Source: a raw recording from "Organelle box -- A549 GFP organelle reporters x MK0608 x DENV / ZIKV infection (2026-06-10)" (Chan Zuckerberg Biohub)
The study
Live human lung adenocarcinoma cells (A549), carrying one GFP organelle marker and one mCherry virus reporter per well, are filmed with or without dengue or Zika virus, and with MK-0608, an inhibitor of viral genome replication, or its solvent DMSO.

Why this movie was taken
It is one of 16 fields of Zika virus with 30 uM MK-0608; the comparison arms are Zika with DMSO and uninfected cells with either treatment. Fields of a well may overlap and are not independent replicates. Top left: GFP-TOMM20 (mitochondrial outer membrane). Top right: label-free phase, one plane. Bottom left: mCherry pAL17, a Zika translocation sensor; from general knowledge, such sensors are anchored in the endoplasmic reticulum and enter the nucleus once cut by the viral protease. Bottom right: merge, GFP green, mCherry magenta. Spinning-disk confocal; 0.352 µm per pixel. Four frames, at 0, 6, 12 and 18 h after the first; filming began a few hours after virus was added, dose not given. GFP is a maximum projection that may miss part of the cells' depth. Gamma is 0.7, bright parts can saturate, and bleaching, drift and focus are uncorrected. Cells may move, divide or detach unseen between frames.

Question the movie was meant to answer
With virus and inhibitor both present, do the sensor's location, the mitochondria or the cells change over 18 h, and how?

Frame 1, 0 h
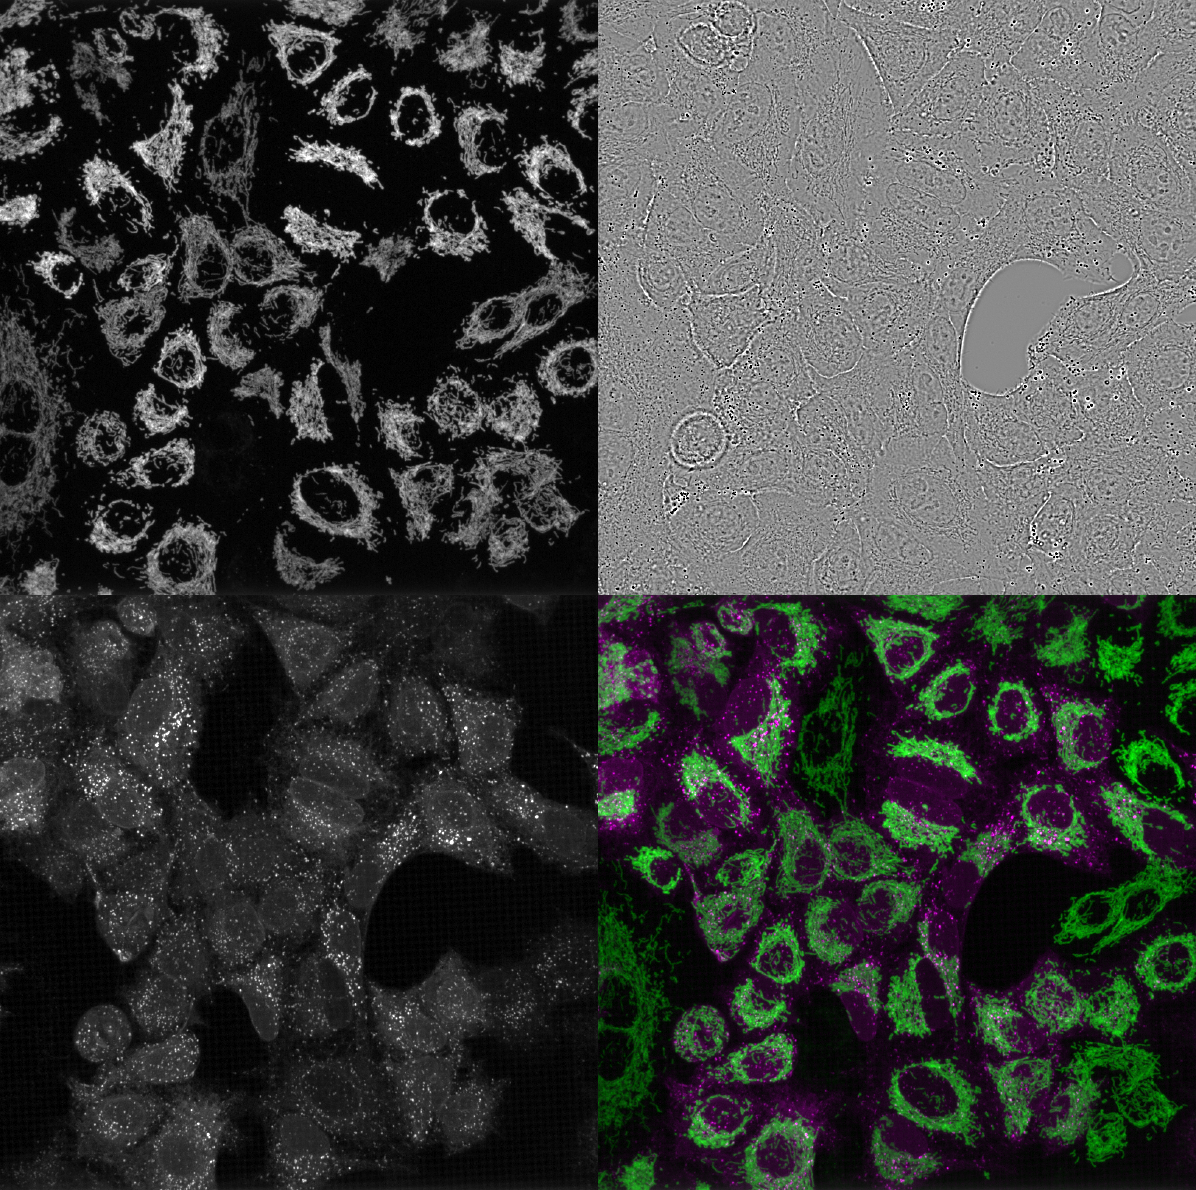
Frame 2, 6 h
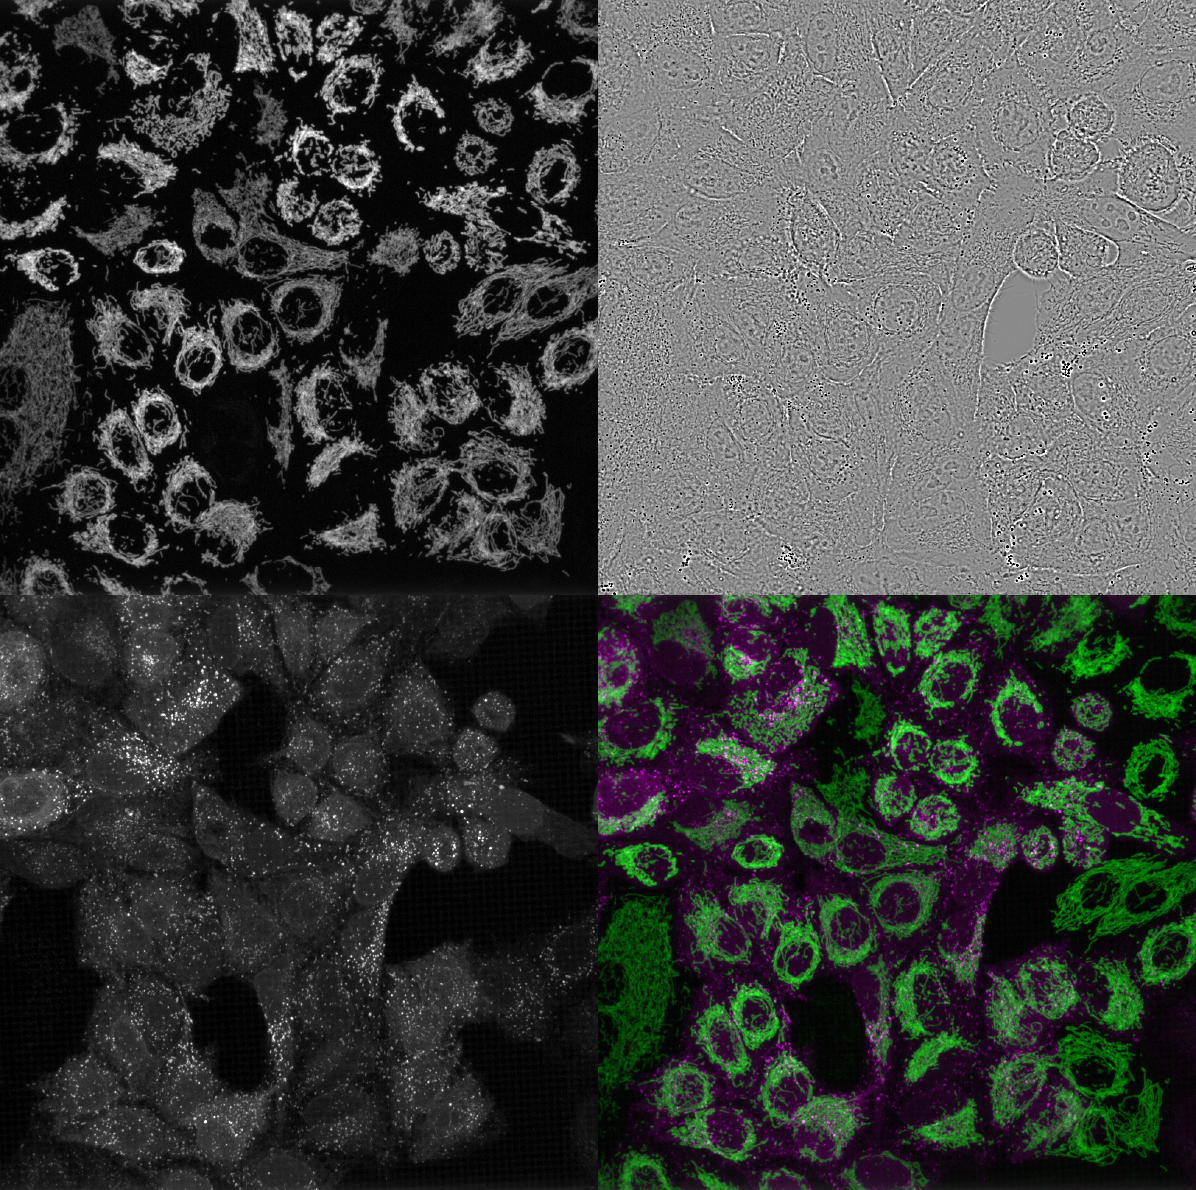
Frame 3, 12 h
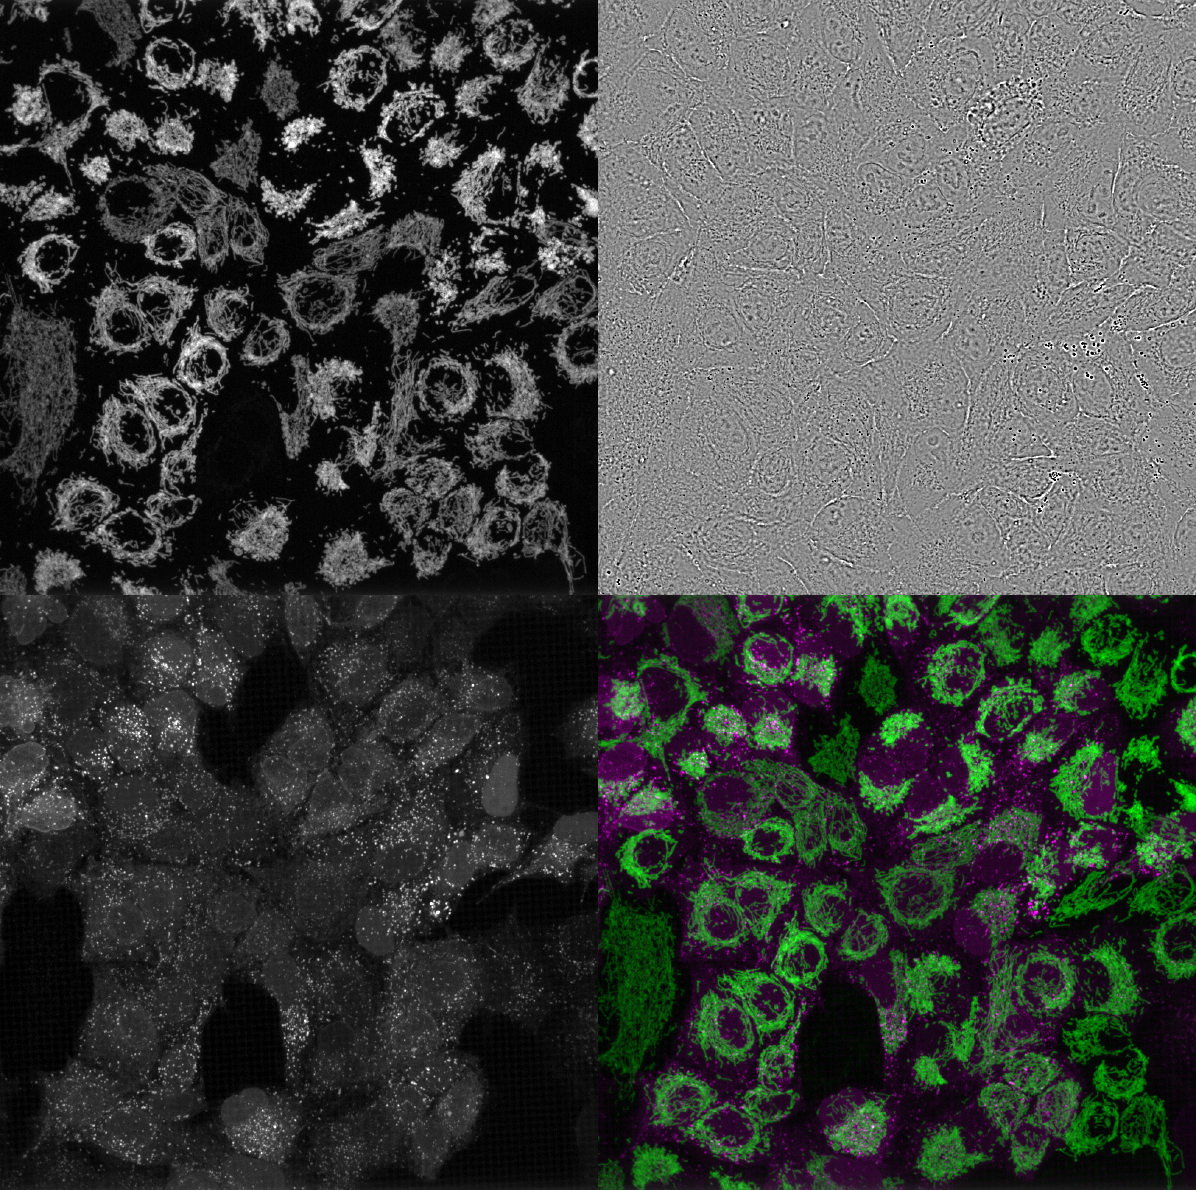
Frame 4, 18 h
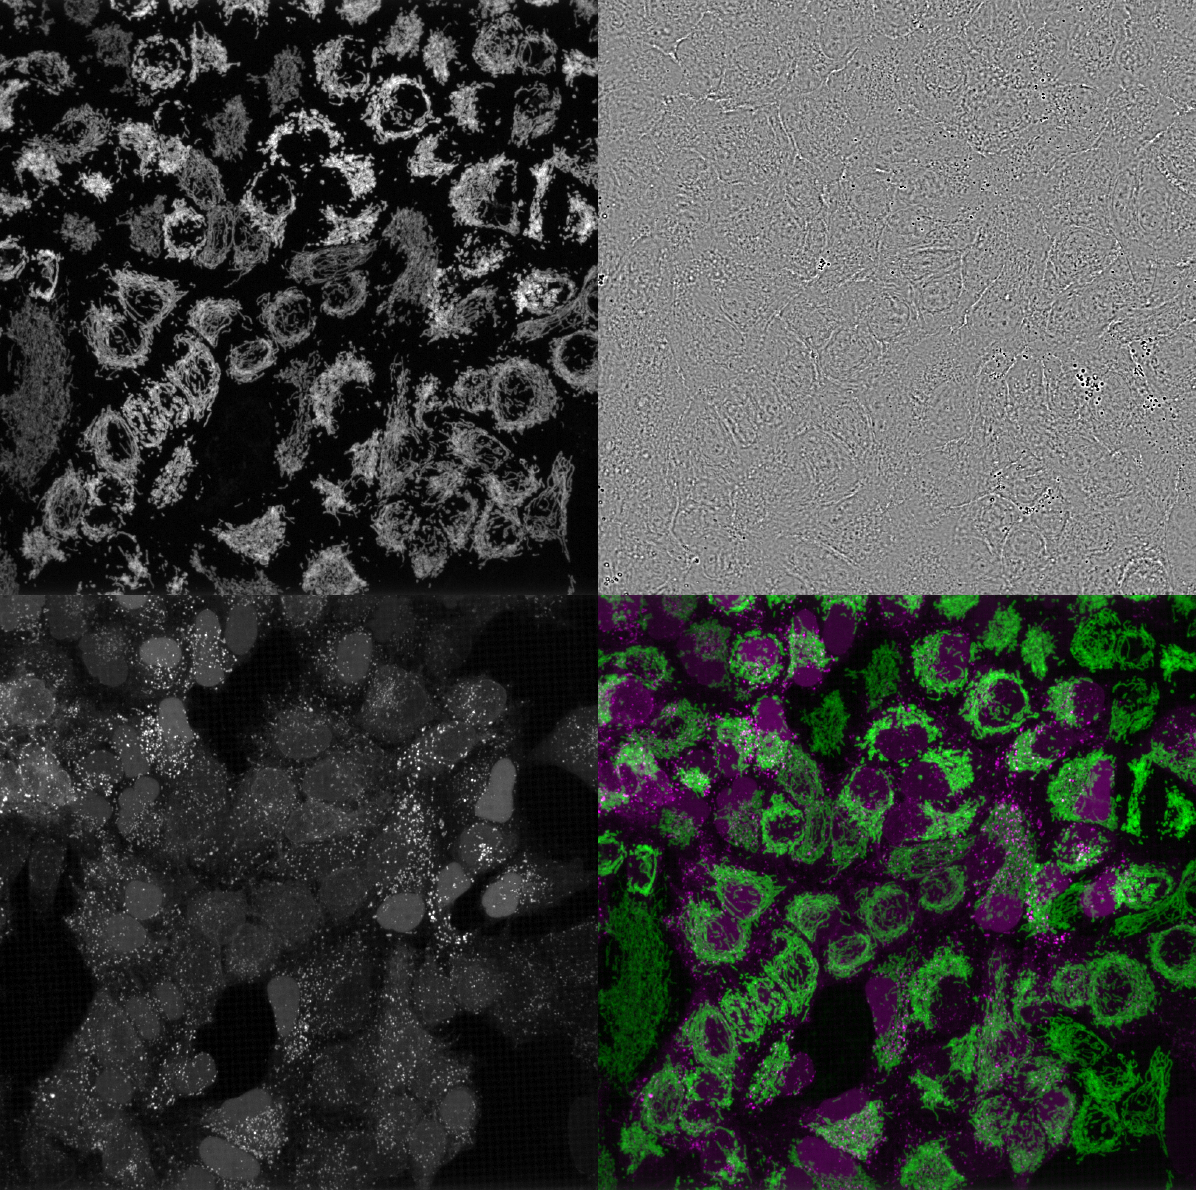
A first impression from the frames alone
The protease sensor enters nuclei late despite 30 uM MK-0608. The frames show few distinct sensor-bright nuclei at 12 h and clearly more at 18 h, while nuclei already bright go on filling. Earlier counts gave 1 then 8 here, against 17 then 20 and 24 in vehicle-treated infected fields, and none or one in uninfected fields. If genome copying were fully blocked, protease could come only from incoming genomes. Inference: either replication escapes the drug, or a small fixed pool of protease slowly frees mCherry, which accumulates because the nucleus retains it. The second would mean the sensor reports cumulative cleavage, not current replication.

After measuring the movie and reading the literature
Zika sensor enters nuclei late despite drug
In three fields of one well of Zika-infected lung cells given 30 micromolar of a drug against viral genome copying, the sensor for the viral protease filled about a quarter of measured nuclei by 18 hours of filming (34 of 139, against 6 of 114 in uninfected cells), less and apparently later than in the one undrugged infected field opened, as partial inhibition would give.

What cannot be settled comes first. There are no viral RNA data, drug doses, protease inhibitor or replicate wells, so why the sensor moves in the drug-treated cells is inferred. What is seen is narrower.

The sensor is thought to sit on the endoplasmic reticulum and enter the nucleus once the Zika protease cuts it (general knowledge). In three of three drug-treated infected fields of one well, sensor-filled nuclei are scarce at 12 h and common at 18 h. Automatic counts over the four frames were 0,0,2,10 in the main movie, 0,0,4,19 and 1,0,6,16 in the others, 1,7,15,17 in one vehicle-treated infected field, and 0-3 per frame in two uninfected fields. Nuclei located from the mitochondrial channel alone agree when pooled: 34 of 139 exceed a nucleus-to-cytoplasm ratio of 1.4 at 18 h, against 11 of 140 at 12 h and 6 of 114 in uninfected cells at 18 h. By that stricter test the main movie alone is borderline (7/45 against 2/49, p=0.08), and at 12 h the drug well is not separable from uninfected cells.

My first ten traced nuclei were chosen partly for being bright at the end. Starting instead from all 12 objects detected at 12 h, nine could be matched and all nine brightened; three could not be matched.

The images are decoded, downsized panels with gamma 0.7. Gamma was undone, saturation is at most 0.1% and the panel mean is flat. The GFP is a projection, so a sensor-filled cell part lying over a mitochondrial gap could mimic a nucleus, but that would affect uninfected fields equally and they stay near the floor.

Partial inhibition is the favoured cause. In A549 cells with Zika at MOI 1, the published IC50 of this compound is 41.7, 14.6 or 60.4 uM by assay, and the authors attribute delayed detection to incomplete blocking (PMC9431523). Vero cells are more sensitive (PMC4862633). A steadily working fixed protease pool should show a steady rise; the population signal is flat and then steepens. Staggered entry or a detection threshold could imitate that, and continued filling fits both ideas.

The lag behind vehicle is roughly 6-12 h by counts per cell area, but per nucleus it is only suggestive (p=0.06-0.07), rests on one field, and that field was sparser from the start. The lower level at 18 h is better supported (34/139 against 10/19).

What is left as new is a single-cell view of a known effect. In this well, the MK-0608 arm should not be assumed free of viral protease late in the movie.

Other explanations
1) Fixed small protease pool from incoming genomes, with mCherry accumulating in nuclei. For: 9 of 9 matched nuclei keep filling from 12 to 18 h, which this also predicts. Against: population signal flat to 6 h, then steepening; 11 uM 7DMA nearly blocks antigen in Vero. Detection threshold, reporter maturation, staggered entry and four time points prevent exclusion. About 12%.

2) Well differences (seeding, virus dose per cell) explain the lag and lower level, drug weak or inactive. For: one well per arm, C5_3 sparser at frame 1, lag statistically weak. Against: nothing direct; untestable here. About 15%.

3) Drug, crowding or ageing without virus. Against: uninfected+MK 0,3,0,0 bright objects and 2/44 nuclei at 18 h. About 2%.

4) Imaging or processing artefact. Against: flat panel mean, little saturation, nuclei defined in the independent GFP channel. About 1%.

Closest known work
Nearest: PMC9431523 (passages opened). Same: A549, Zika, 7DMA; dose-dependent delay attributed to incomplete blocking, IC50 41.7/14.6/60.4 uM. Differs: whole-culture impedance over days, no single cells or protease sensor. Left as new: only the single-cell protease-sensor view, in one well.

PMC5850402 (passages opened): A549 with ER-anchored ZIKV NLS-GFP reporter; nuclear entry first seen 8-9.5 h after infection at MOI 10, matching NS3 expression; none in mock. Differs: no polymerase inhibitor in the passages read.

PMC4862633 (passages opened): 7DMA against ZIKV in Vero, EC50 1.3-20 uM by assay, antigen almost blocked at 11 uM. Differs: endpoint assays, other cells.

PMC9640912 (passages opened): FlavER, protease-cleaved nuclear reporter with single-cell DENV kinetics in U2OS. Differs: no MK-0608 seen in the passages read.

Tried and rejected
First detector, contrast alone, counted whole bright cells beside gaps (uninfected up to 14 at the 1.5 cut); replaced by one requiring low GFP inside. Smooth-bright area fraction agrees in direction (main 0.014 to 0.051) but not strictly: main starts 0.014, 0.008, 0.015, and uninfected reaches 0.015. Ten hand-matched nuclei were biased by selection and replaced by detections chosen at 12 h. Thresholds 1.2-1.8 give the same D5 direction. Blind scoring was not possible after viewing. Per-nucleus growth curves could not be fitted with four frames. Mitochondria not assessed. C5_6, D5_13 and the second uninfected fields not opened (five-movie limit).

